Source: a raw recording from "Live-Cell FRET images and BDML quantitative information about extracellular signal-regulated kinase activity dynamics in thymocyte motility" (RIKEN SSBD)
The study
The authors use two-photon time-lapse imaging (840 nm) of Lck-EKAREV-NLS mice, whose T-lineage cells carry a nuclear FRET biosensor of ERK activity; other cells express tdKeima. The collection covers a lymph node in a living mouse, an intact explanted thymic lobe, and thymic slices, some seeded with sorted thymocytes with or without a MEK inhibitor.

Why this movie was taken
It is the intact-lobe recording, showing cortical thymocytes with no recorded treatment. Both panels show the same field in one optical plane. Left: green, biosensor (CFP + FRET); magenta, red channel (tdKeima in non-T cells, plus autofluorescence); blue, probably collagen second harmonic; white, autofluorescent cells. Right: FRET/CFP ratio from blue (0.77, lower ERK activity) through green and yellow to red (1.38, higher); brightness follows intensity. Colour in autofluorescent bodies and dim gaps does not report ERK, and ratio scales are not comparable between movies. Channel identities are partly inferred. Each panel is 169 µm wide; 81 frames, about 15 s apart, span 20 min. Offset was subtracted and images smoothed; drift and bleaching are uncorrected. Cells can leave the single plane.

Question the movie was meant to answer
How do ERK activity and position of individual thymocytes behave over time in the intact cortex?

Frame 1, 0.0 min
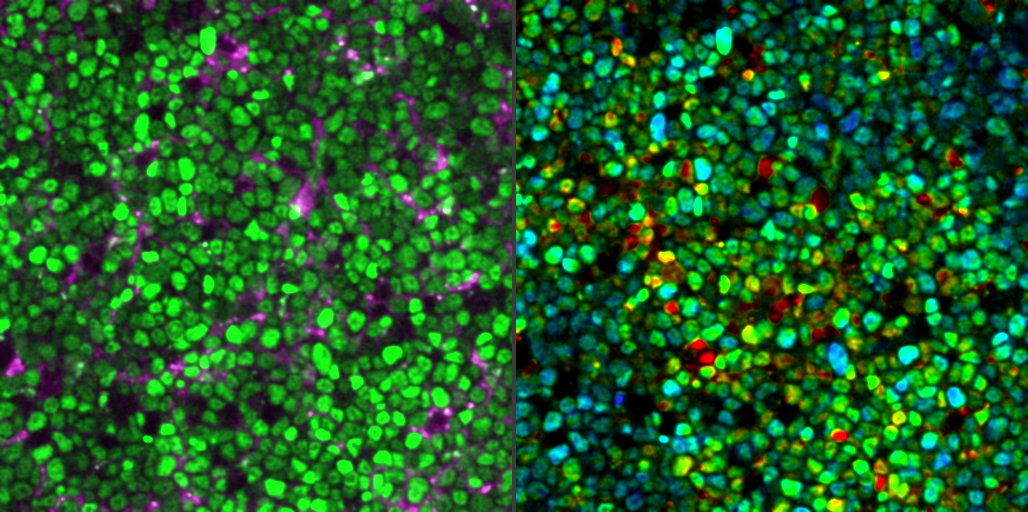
The outer thymus trains T cells. In the mouse cortex, most thymocytes are CD4⁺CD8⁺ cells crawling through a mesh of epithelial cells, dendritic cells and macrophages, testing new T-cell receptors on self-peptide–MHC. Receptor engagement drives Ras, Raf, MEK and then ERK. Weak or intermittent signalling is known to favour positive selection, whereas strong signalling can lead to deletion. ERK phosphorylates the EKAREV-NLS biosensor, which folds and raises its FRET/CFP ratio, so each nucleus reports its own cell's recent kinase–phosphatase balance. The movie follows that balance and cell position with no recorded treatment.

At the start, thymocytes are packed nucleus to nucleus, and tdKeima-positive or autofluorescent processes, probably stroma and phagocytes, thread between them. Biosensor level varies widely between cells, but the ratio largely corrects for this: bright nuclei include both low- and high-ratio cells. Most thymocytes sit at low to intermediate ERK activity, and scattered cells are higher, often beside low neighbours, which argues for cell-by-cell signalling over a uniform tissue-wide signal. A few large nuclei with low ratios may be blasts. The dim high-ratio patches in stromal gaps are probably autofluorescence, and even the brightest high-ratio bodies need checking against it. One frame cannot show whether high cells are pulsing or steadily active.

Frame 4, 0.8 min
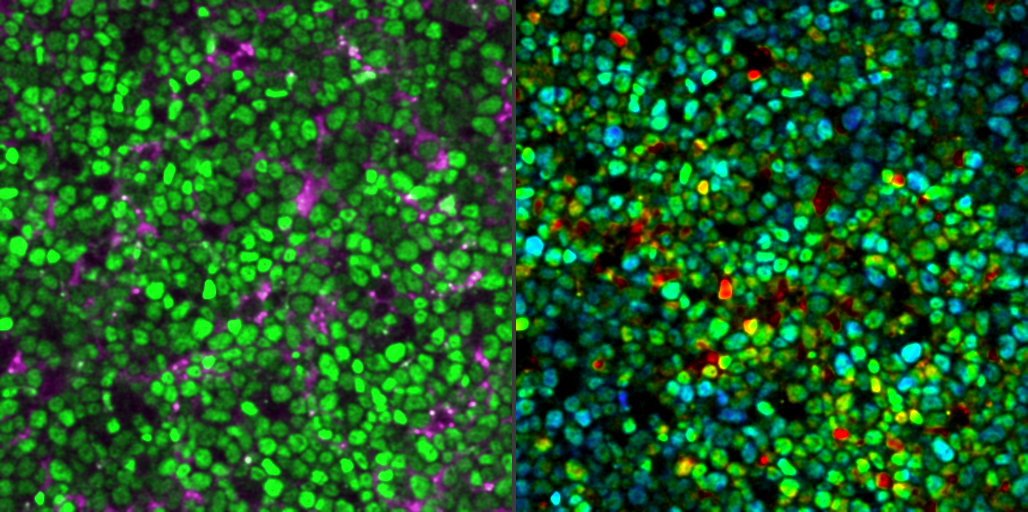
The cortex keeps its mosaic of mostly low-to-intermediate ERK thymocytes with scattered high cells, but the sampled cells largely change. Between 0.2 and 0.5 min nuclei are replaced across the field in one step, with little turnover just before or after, while the larger stromal processes stay recognisable. Cortical thymocytes are known to crawl only several µm per minute, so they could not all exchange places in 15 s; the optical plane probably shifted by a few µm. High-ratio nuclei that appear, including a bright elongated one, therefore cannot be scored as ERK activation, nor vanished ones as shut-off.

A few bodies still visible across the shift are more informative. One compact high-ratio body and a large low-ratio nucleus both remain, arguing against switching within seconds, as expected from a biosensor that generally responds over minutes. Persistence does not exclude autofluorescence in the high one. After the shift, neighbours move only slightly; a small ratio rise in the elongated nucleus needs more frames.

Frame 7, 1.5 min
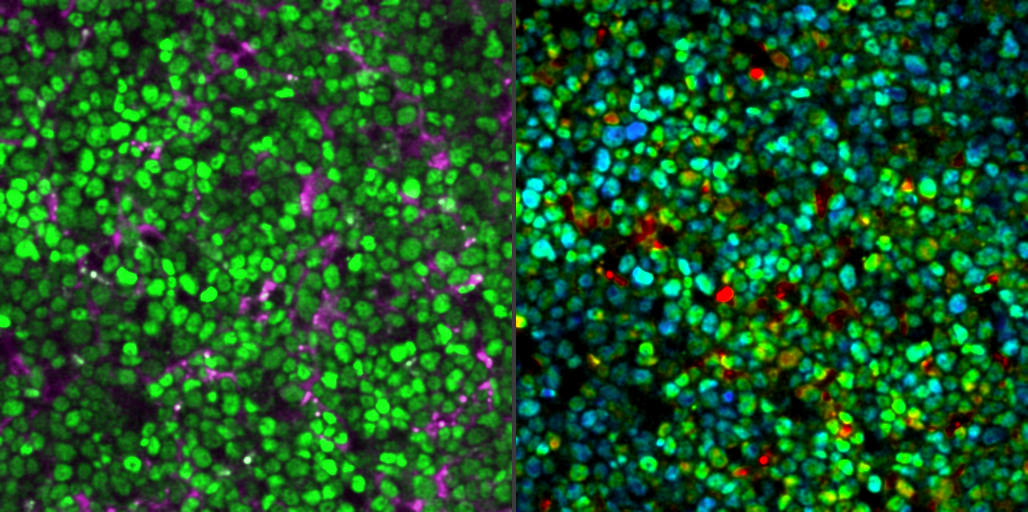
One thymocyte stands out as probably holding high ERK activity: the elongated nucleus noted earlier becomes more uniformly high in ratio by 1.0 min and stays there through 1.5 min. It is also bright in the biosensor channel without the white signature of autofluorescence, so real kinase activity is likely, although a change in focal depth could still account for part of the rise. The nucleus rounds and tilts while barely moving. TCR-triggered signalling is known to slow thymocytes, but under a minute is too short to call arrest. The compact high-ratio body also persists and carries biosensor signal, making autofluorescence less likely.

Other high nuclei narrow or dim while keeping a raised ratio, as expected of cells leaving the plane rather than switching ERK off. Beside the large low-ratio nucleus, a second becomes clear; with no visible condensation or splitting, it probably entered the plane. A high-ratio rod at a stromal gap coincides with a white spot and is probably autofluorescent.

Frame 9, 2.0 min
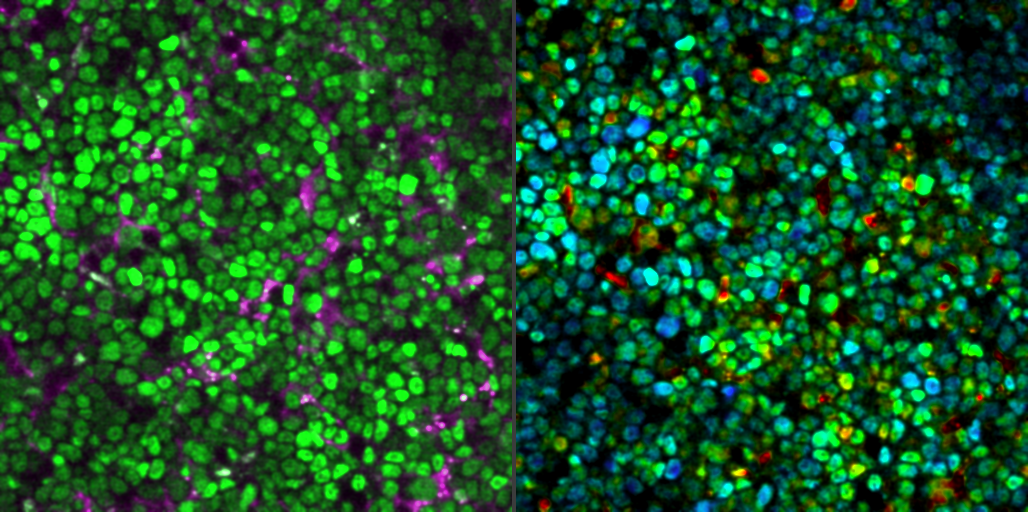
The cortex keeps its mosaic of ERK states, but the cells sampled change again. Nuclei are replaced across much of the field between 1.5 and 1.8 min, then mostly stay traceable to 2.0 min, while larger stromal processes remain. As before, the optical plane probably shifted by a few µm, which is too abrupt for crawling.

The high-ERK thymocyte is therefore lost to follow-up. A smaller, lower-ratio body occupies its place at 1.8 min and is replaced by a different shape by 2.0 min. Biosensor signal there also covers less area, so this is better read as the nucleus leaving the plane than as ERK shutting off.

The compact high-ratio thymocyte present since the start gives the better evidence for sustained activity: it stays within about 3 µm of its first position and still reads about 1.27 at 2.0 min, down from the top of the scale, with strong biosensor signal and no autofluorescent signature. The slight decline could be partial shut-off or tilting. A second nucleus also stays in view and keeps its intermediate-to-high ratio while rounding, consistent with activity lasting beyond seconds. The new high-ratio body beside a large intermediate-ratio nucleus coincides with autofluorescence, so it is not evidence of activation.

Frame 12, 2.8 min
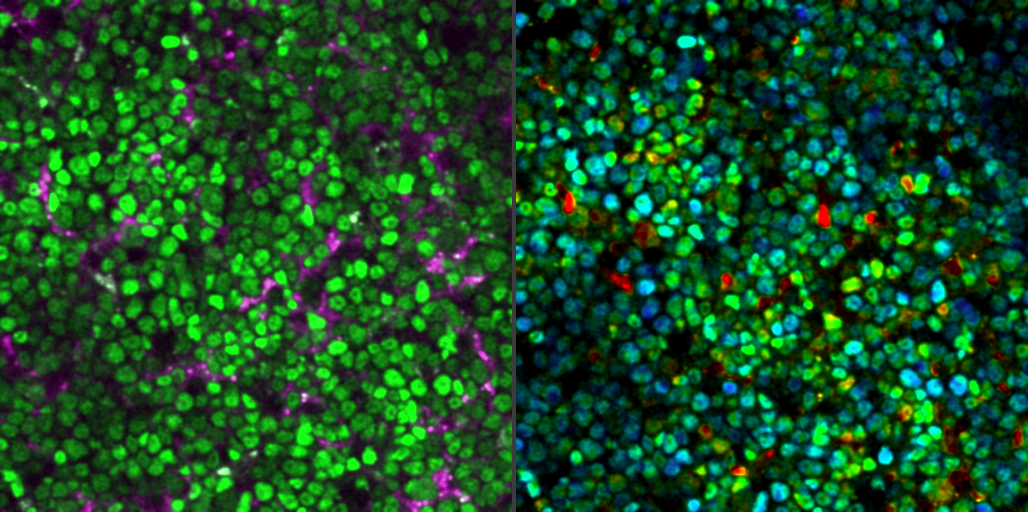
The cortex again shows no tissue-wide ERK change. Most nuclei can be followed from 2.0 to 2.5 min with small shape changes and displacements, then many neighbours are replaced together by 2.8 min while the stromal processes remain, fitting another plane shift rather than a burst of crawling.

The steadier stretch is the useful part. Several large nuclei hold low ratios, while a small nucleus a few cells away goes from yellow-green to orange by 2.5 min. This may be a real ERK rise in one thymocyte, but it is small and the shift leaves only elongated yellow-orange bodies there, so its course cannot be followed.

At 2.8 min, a compact high-ratio body with biosensor signal appears against a central tdKeima-positive process. It could be a high-ERK thymocyte touching stroma, where self-peptide–MHC might be presented, but it arrives with the shift and overlaps existing stromal signal, so it is not evidence that contact triggered ERK. The high-ratio rod on the white process persists and remains probably autofluorescent.

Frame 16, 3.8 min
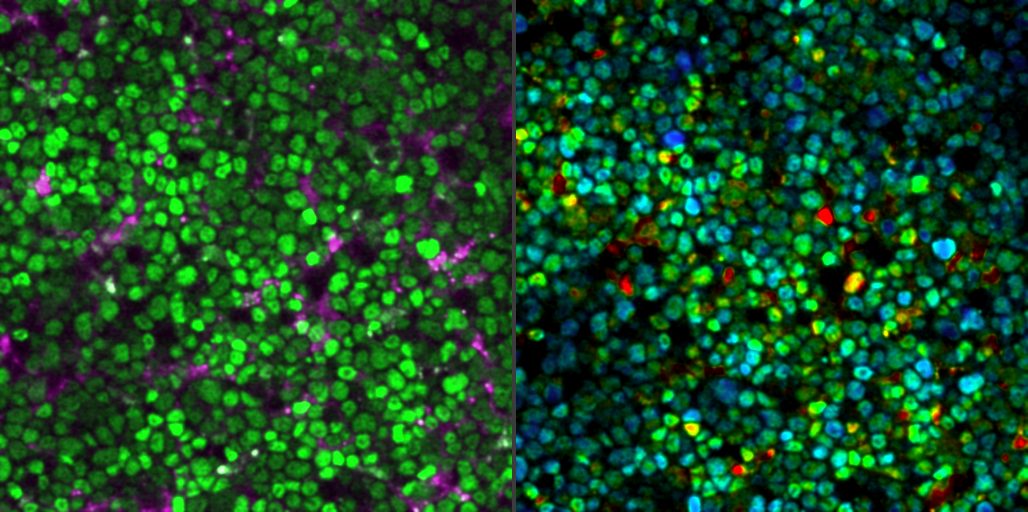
Two thymocytes now give the clearest evidence so far that ERK activity lasts for a minute or so in single cells. The bright high-ratio body against the central tdKeima-positive process stays there throughout, first elongating and then becoming compact while its biosensor signal remains strong and its red signal low. It is probably a high-ERK thymocyte that is barely moving. Nearby, beside a dark gap, a nucleus goes from a ratio of about 1.13 to 1.22 in the single step between 2.8 and 3.0 min, then holds 1.22–1.23 to 3.8 min without moving. It is better read as a cell with steadily raised ERK than as a gradual rise. The tissue is steady at that step, but the nucleus also changes shape, so tilting or focal depth could account for part of it.

Stromal proximity alone does not predict ERK state: a large, bright thymocyte beside another tdKeima-positive process keeps a low ratio from 3.0 min onward. Whether a TCR meets a suitable ligand may matter more, though this movie cannot show that.

Beside the leftmost process, a high-ratio body falls to an intermediate ratio, but it also shrinks and overlaps stromal signal, so ERK shut-off and loss from the plane cannot be separated.

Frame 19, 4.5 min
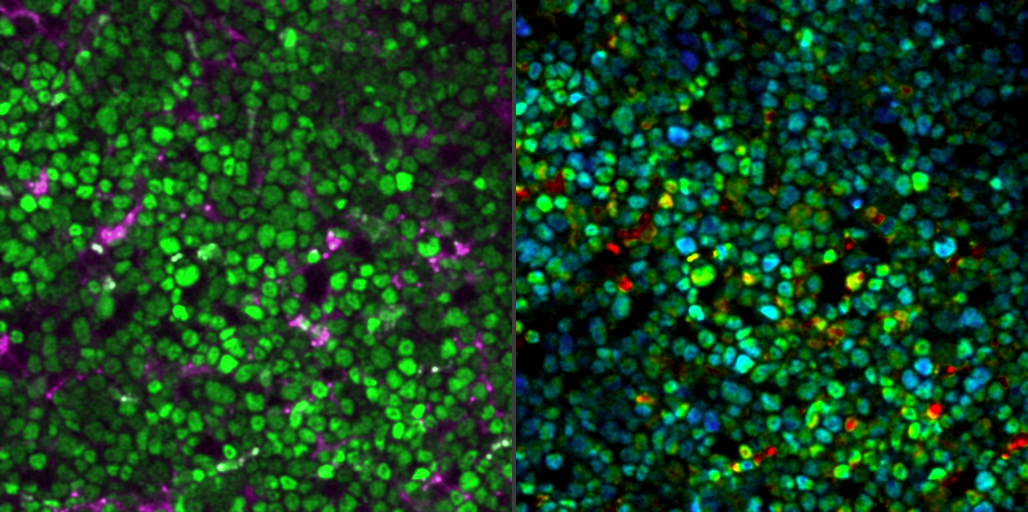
No thymocyte shows a convincing ERK shut-off in this stretch. The nucleus beside the dark gap keeps a raised ratio, easing only from about 1.23 to 1.18 by 4.5 min, a change no larger than the usual frame-to-frame scatter of a single nucleus. It barely moves while narrowing slightly, and a high-ratio rim that may be stromal complicates the reading. A small decline as phosphatases overtake waning TCR input is possible but not shown. A neighbour across the gap keeps its lower ratio.

The central high-ERK thymocyte likewise shows no shut-off: it shrinks at 4.0 min while still high, then disappears by 4.2 min as its stromal process fades. Widespread nuclear replacement at that step fits another plane shift. A small high-ratio nucleus that comes into view elsewhere at the same step therefore cannot be scored as ERK switching on.

A large low-ratio nucleus and a bright intermediate one hold their states. The bar that flips from intermediate to high and back coincides with autofluorescence and is not an ERK pulse.

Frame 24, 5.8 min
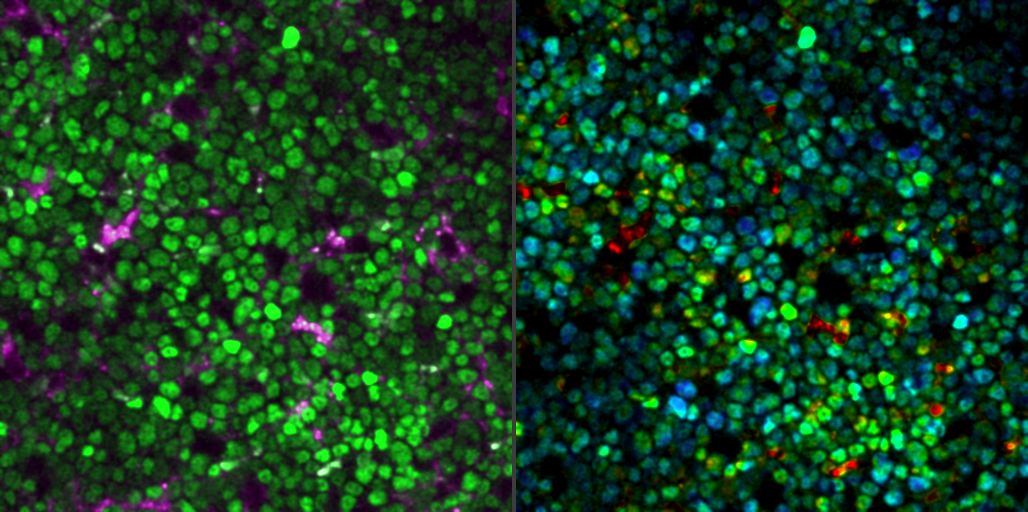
A small thymocyte shows raised, fluctuating ERK activity, and is only a weak pulse candidate. Its nucleus was already high when it came into view at 4.2 min, reads about 1.24 at 4.5 min and 1.33 at 4.8 min, reaches the top of the ratio range at 5.0–5.2 min, then drops to about 1.2 at 5.5–5.8 min while staying within 1 µm. The climb fits TCR signalling through MEK, but it starts from a raised level. The fall within one 15 s step is faster than this biosensor usually resets, and the nucleus also shrinks slightly, so it is probably partly tilting or slipping out of the plane.

Its larger neighbour edges up from about 1.13 to 1.20 by 5.0 min while still near full size, then shrinks from 5.2 min but remains intermediate, which looks like departure from the plane without shut-off. The raised nucleus beside the dark gap is replaced by a smaller, lower-ratio body by 4.8 min, so its later course is unknown.

A bright thymocyte above the central stromal process holds an intermediate ratio from 5.0 to 5.8 min, almost stationary, while large low-ratio nuclei elsewhere stay low. Cells therefore still behave individually, with no tissue-wide ERK change.

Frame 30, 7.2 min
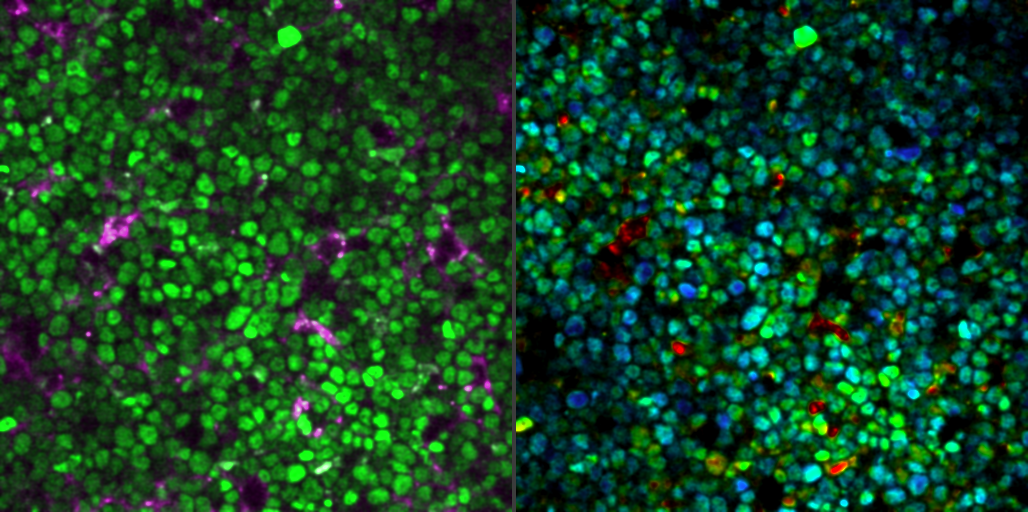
Thymocytes keep their individual ERK states, and this stretch weakens the earlier case for rapid shut-off. The small nucleus that fell at 5.5 min keeps its position, climbs back to a ratio of about 1.3 at 6.0–6.2 min, then shrinks while still raised and disappears by 6.8 min. It is most simply one cell whose ERK stayed high, the earlier fall being largely a depth effect.

Two bright intermediate-ratio thymocytes above and beside the central stromal process also hold their ratios while shrinking, as expected of nuclei leaving the plane. Near the top, a much brighter nucleus broadens without a clear ratio change; high biosensor level therefore does not mean high ERK.

A low-ratio nucleus elongates, with only a slight ratio rise that is not convincing activation. A compact high-ratio nucleus is already at the top of the range when first seen at 6.5 min and stays there to 7.2 min. It carries strong biosensor signal and no red or autofluorescent signal, so it is probably a high-ERK thymocyte, but it enters from outside the plane and its onset was missed.

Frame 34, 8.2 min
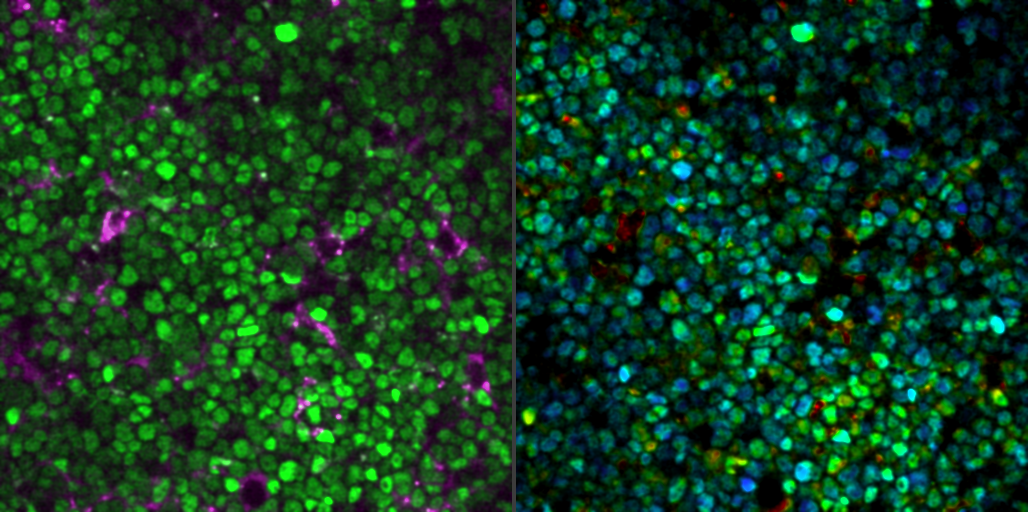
A low-ERK thymocyte is now probably crawling along stroma. Its bright, elongated nucleus appears beside the central tdKeima-positive process at 7.8 min, then moves about 5 µm along it by 8.2 min while rounding up. Nearby nuclei hardly move, so this is unlikely to be tissue drift, though tilting through the plane could add to it. Its ratio stays low, so touching stroma did not raise ERK within this half minute.

A few cells away, an intermediate-ratio nucleus keeps its place but changes from round at 7.5 min to rod-shaped by 8.2 min. If it is the same cell, it is being squeezed or is extending between neighbours without a clear ERK change. Motile cells having lower ERK would fit TCR signalling slowing thymocytes, but two cells cannot test that.

The compact high-ratio body first seen at 6.5 min is gone by 7.8 min, when many neighbours are also replaced, so it probably left the plane and is not evidence of ERK shut-off.

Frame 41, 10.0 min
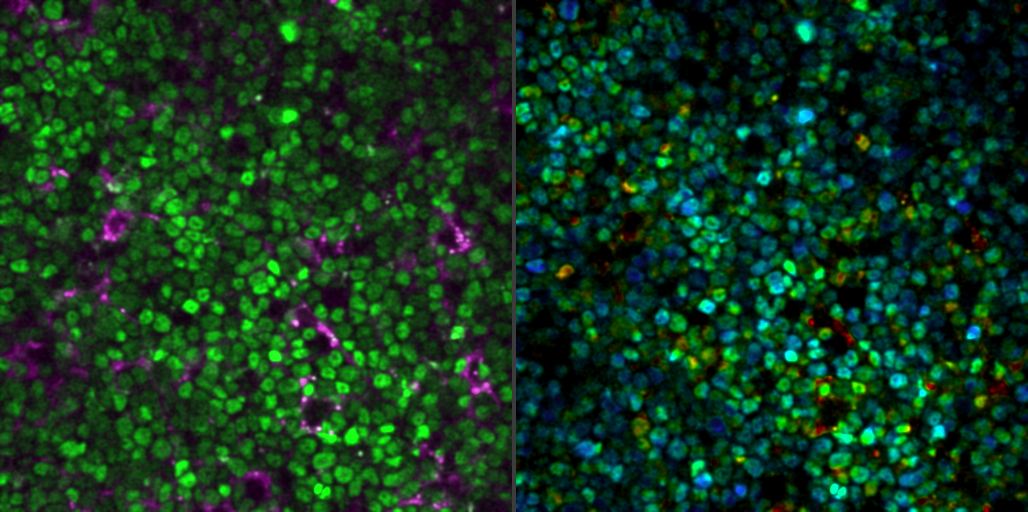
The low-ERK thymocyte probably leaves its stromal contact. Its bright nucleus, beside the central tdKeima-positive process at 8.5 min, passes the end of that process by 9.0 min, then slows from about 12 to about 5 µm/min, having covered about 12 µm since 8.2 min. Unselected cortical thymocytes are reported to move at 6–8 µm/min and selected ones at 12–16 (PMC4528182), so this is a fast cell. The ratio stays at about 0.92–0.96 to 9.8 min, so this contact produced no detectable delayed ERK rise. Many neighbours are replaced between 8.5 and 8.8 min, so its identity is probable rather than certain.

Far to the left, another thymocyte gives the best ERK pulse candidate so far. Its nucleus climbs stepwise from about 1.07 at 8.2 min through 1.26 at 8.8 min to the top of the range by 9.2–9.5 min, then eases to 1.27 by 10.0 min, within about 2 µm. It is brighter in biosensor than many neighbours, with steady intensity and no autofluorescent signature. TCR input may have risen and begun to fade, although the 8.5–8.8 min shift falls within the rise and the fall is only partial.

Lower down, a dark space about 9 µm wide, ringed by tdKeima-positive or autofluorescent puncta, persists from 8.8 min. It is probably a stromal or phagocyte body entering the plane. Adjacent thymocytes are mostly at intermediate ratios, with no coordinated activation.

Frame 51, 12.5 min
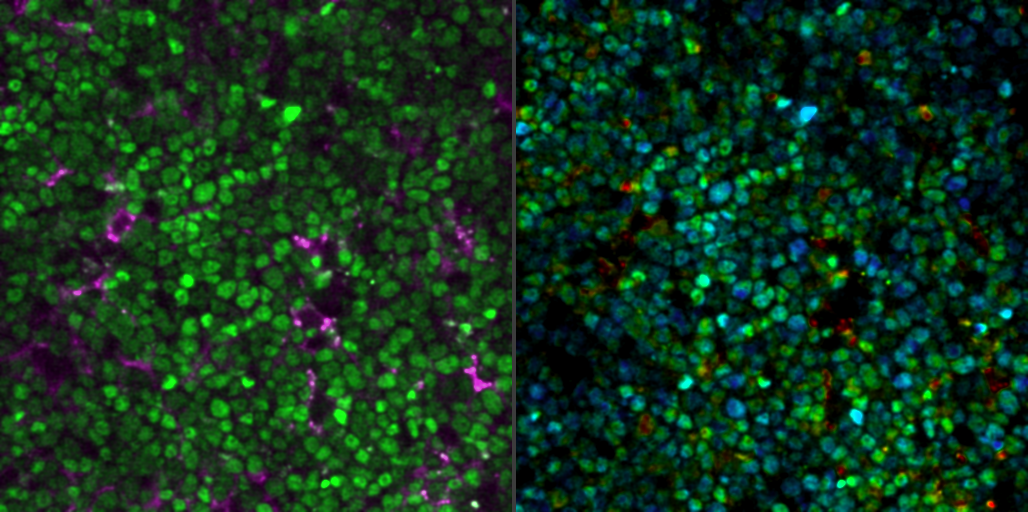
The clearest change involves the stromal mesh. The dark space ringed by tdKeima-positive or autofluorescent puncta is still wide at 10.8 min, then narrows from 11.2 min to a slit beside one thin process, while nuclei occupy its former edge. The dark space beside the central process broadens. A phagocyte or epithelial cell could be reshaping, but nuclei are also replaced elsewhere, so slow depth drift also remains possible.

Thymocyte ERK remains individual. A bright low-ratio thymocyte near the top barely moves for the whole 2.5 min, and another left of the central process holds place and ratio from 10.5 to 12.0 min. Low ERK therefore does not guarantee movement, which weakens the simple link suggested by the crawling cell.

The pulse candidate on the left is still raised at 10.5 min, at about 1.29, then narrows, dims and is lost by 11.0 min, so its ERK was never seen to return to a low level. Another nucleus rises from an intermediate ratio at 10.5 min to a higher one at 10.8 min and returns by 11.2 min, a weak pulse candidate because it is then lost. Intermediate-ratio bodies beside the enlarged space overlap autofluorescence, so they are not evidence of contact-triggered ERK.

